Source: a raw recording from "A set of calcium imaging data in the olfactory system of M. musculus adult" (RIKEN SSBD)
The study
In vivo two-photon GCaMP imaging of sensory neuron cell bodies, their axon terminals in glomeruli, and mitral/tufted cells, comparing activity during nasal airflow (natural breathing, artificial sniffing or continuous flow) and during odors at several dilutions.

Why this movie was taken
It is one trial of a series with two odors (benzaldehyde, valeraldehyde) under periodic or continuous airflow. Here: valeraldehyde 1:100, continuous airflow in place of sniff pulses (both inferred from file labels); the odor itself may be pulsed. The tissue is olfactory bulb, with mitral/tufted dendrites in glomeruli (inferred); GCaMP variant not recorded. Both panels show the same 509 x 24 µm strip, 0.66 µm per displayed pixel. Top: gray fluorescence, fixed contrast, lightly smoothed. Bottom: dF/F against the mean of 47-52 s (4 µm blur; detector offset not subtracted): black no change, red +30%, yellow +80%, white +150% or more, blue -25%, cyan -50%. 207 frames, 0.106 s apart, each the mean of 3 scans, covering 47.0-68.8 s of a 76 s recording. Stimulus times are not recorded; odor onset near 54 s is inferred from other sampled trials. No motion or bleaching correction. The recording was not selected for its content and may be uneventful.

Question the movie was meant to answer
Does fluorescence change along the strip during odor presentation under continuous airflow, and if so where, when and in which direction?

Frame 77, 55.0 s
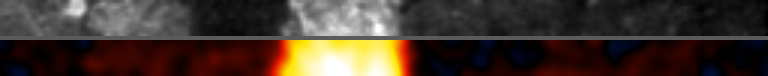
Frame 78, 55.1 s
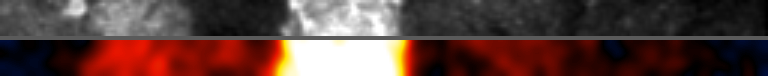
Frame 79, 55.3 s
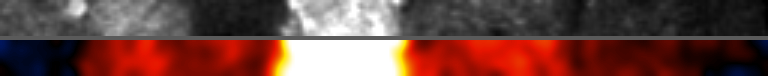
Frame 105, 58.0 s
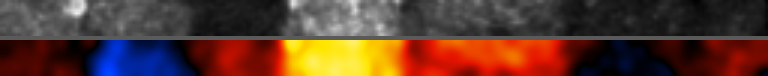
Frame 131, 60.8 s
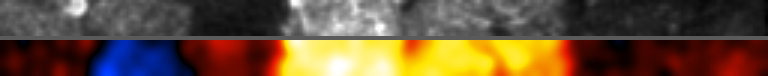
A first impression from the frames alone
The bright glomerulus flips from excitation to pulse-free suppression, skipping over the excited dim glomerulus. Seen: it rises about 24% at 55.1 s, crosses baseline by 55.6 s, then stays 9-15% below until it begins recovering at 61.2 s, within a few tenths of a second of the last pulse. The dim glomerulus between it and the strong one stays raised. The suppression is nearly flat although the drive to other glomeruli pulses every 0.6 s. Inference: a short excitatory transient, then loss of tonic input or selective interneuron inhibition that averages over pulses. Simple distance-dependent lateral inhibition does not predict a skipped neighbour. Because calcium may already be at a floor, the flatness could also be a floor effect.

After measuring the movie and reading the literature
Bright glomerulus briefly excited, then suppressed by valeraldehyde
One spot of the mouse olfactory bulb lights up for about half a second when the odor valeraldehyde starts, then stays dimmer than before until the odor stops, in all three valeraldehyde trials, probably from one animal.

Two tests the interpretation needs could not be run: there is no sensory-terminal or glutamate signal, and no structural channel. A third came out weak. The dim glomerulus, said to be skipped, keeps a clear rise after spill correction in only 2 of 3 valeraldehyde trials, and its baseline of 6-11 counts is too low to show suppression.

The excitation and suppression themselves are there. In movie 69 the bright glomerulus reaches +37% at 55.15 s, crosses baseline at 55.57 s and averages -19% late in the odor; against a baseline taken just before the odor this is -16 to -18%, because the signal had already slipped 2.3%. The gray panel inflates these values. The same sequence occurs in 3 of 3 valeraldehyde trials, two with continuous and one with periodic airflow, and half recovery follows the last pulse by 0.5-1.2 s.

Processing is unlikely to have made it. Lateral drift is 0.2 px or less in movie 69, and bleaching accounts for about 2%. Averaging three scans leaves about six samples per pulse, enough for the strong glomerulus to show its pulses. Spill from that glomerulus would raise the signal, so it can hide suppression but not create it. Axial focus is untested, and the soma drifts up 8% late in the odor.

Benzaldehyde limits the claim. It excites the same glomerulus for 3-4 s, then takes it below baseline while the odor is still on, in 3 of 3 trials, without prompt recovery. The sign flip is therefore not unique to valeraldehyde; the speed and quick release are. Benzaldehyde also shows that -19% is not a floor, since the glomerulus falls to -57%.

The suppression is nearly flat, not pulse-free. Under continuous airflow a 1.1-1.5% rhythm stays above shuffle in 2 of 2 trials, against 53-60% in the strong glomerulus. Under periodic airflow the rhythm is 5%, and neighboring signals explain 85% of it, so spill and shared airflow input cannot be told apart.

The cause is inferred: reduced drive, lateral inhibition and adaptation all remain. The nearest opened paper, PMC8059884, found suppressed mitral/tufted calcium nearly always with suppressed glutamate, which favors reduced drive by analogy. Sparse inhibition roughly constant to 1 mm (PMC6367436) would make a skipped neighbor ordinary. Biphasic and suppressed glomeruli are established; what remains new is the timing in this one glomerulus under this airflow, probably in one animal. The likely source, Iwata and colleagues 2017 (from memory), could not be opened.

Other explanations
1. Calcium floor explains the flatness: about 0.05. Against: the same glomerulus falls to -57% in movie 65 from a similar F0 (71 against 76).
2. Movement or focus change: about 0.03. Against: lateral drift 0.2 px or less in 69, neighbors move in opposite directions, repeats 3 of 3. Not directly tested: axial focus. The soma's late +8% is unexplained.
3. Adaptation or after-effect of the excitation: about 0.2. For: benzaldehyde's larger excitation leaves a long depression, 3 of 3. Against: suppression ends 0.5-1.2 s after the last pulse, 3 of 3 valeraldehyde trials.
4. Slow indicator averages out the pulses: about 0.15 as the whole account of flatness. Against: the region shows a 10% rhythm at 0.6 s before odor in movie 70. Spill could contribute to that as well.
5. Transient is spill from the strong glomerulus: about 0.03. Against: it ends while the strong one stays high.
6. Bleaching or slow baseline decline: about 0.02 as the whole account, but it explains about 2% of the fall in movie 69.

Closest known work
Nearest: PMC8059884 (opened in passages). Same: suppressed and biphasic glutamate signals at mitral/tufted dendrites in mouse glomeruli (biphasic 3.5%, purely suppressed 7.2% of glomerulus-odor pairs), with suppressed calcium nearly always accompanied by suppressed glutamate. What is left as new: only this airflow condition and the one-pulse timing, in one glomerulus.
PMC11908152 (opened in passages). Same: mitral/tufted glomerular GCaMP with excited and suppressed glomeruli in one field; models interglomerular inhibition. Differs: concentration series; I read no fast sign flip.
PMC6367436 (opened in passages). Same: strong lateral inhibition is sparse, spots spread at random and roughly constant to 1 mm, so a skipped neighbor is expected. Differs: optogenetics and spikes.
PMC6597857 (opened in passages). Same: suppression in mitral and tufted cells and some sensory inputs. Differs: single inhalations.
PMC7335155 (opened in passages). Same: mouse sensory terminals with inhibitory responses. Differs: mainly mixtures.

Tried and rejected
Floor effect: rejected as the account of flatness. Lateral drift: rejected. Strictly pulse-free suppression: rejected by shuffle in 2 of 2 continuous trials; the phase differs from the strong glomerulus by about 47 deg, and neighbors explain only 30% of it in a regression, so its origin is open. Surviving airflow rhythm in movie 70: withdrawn as evidence, neighbor R2 0.85. Dim glomerulus as a clean counterexample: rejected. A flip unique to valeraldehyde: rejected, benzaldehyde flips later, 3 of 3. My earlier pre-odor null stopped at 52 s and shared its reference window; replaced with a local baseline. Latency order: unresolved at 0.1 s frames. One sub-pixel registration in movie 66 failed for two blocks (-13.6, 44.6 px), so drift there is unmeasured at those times.

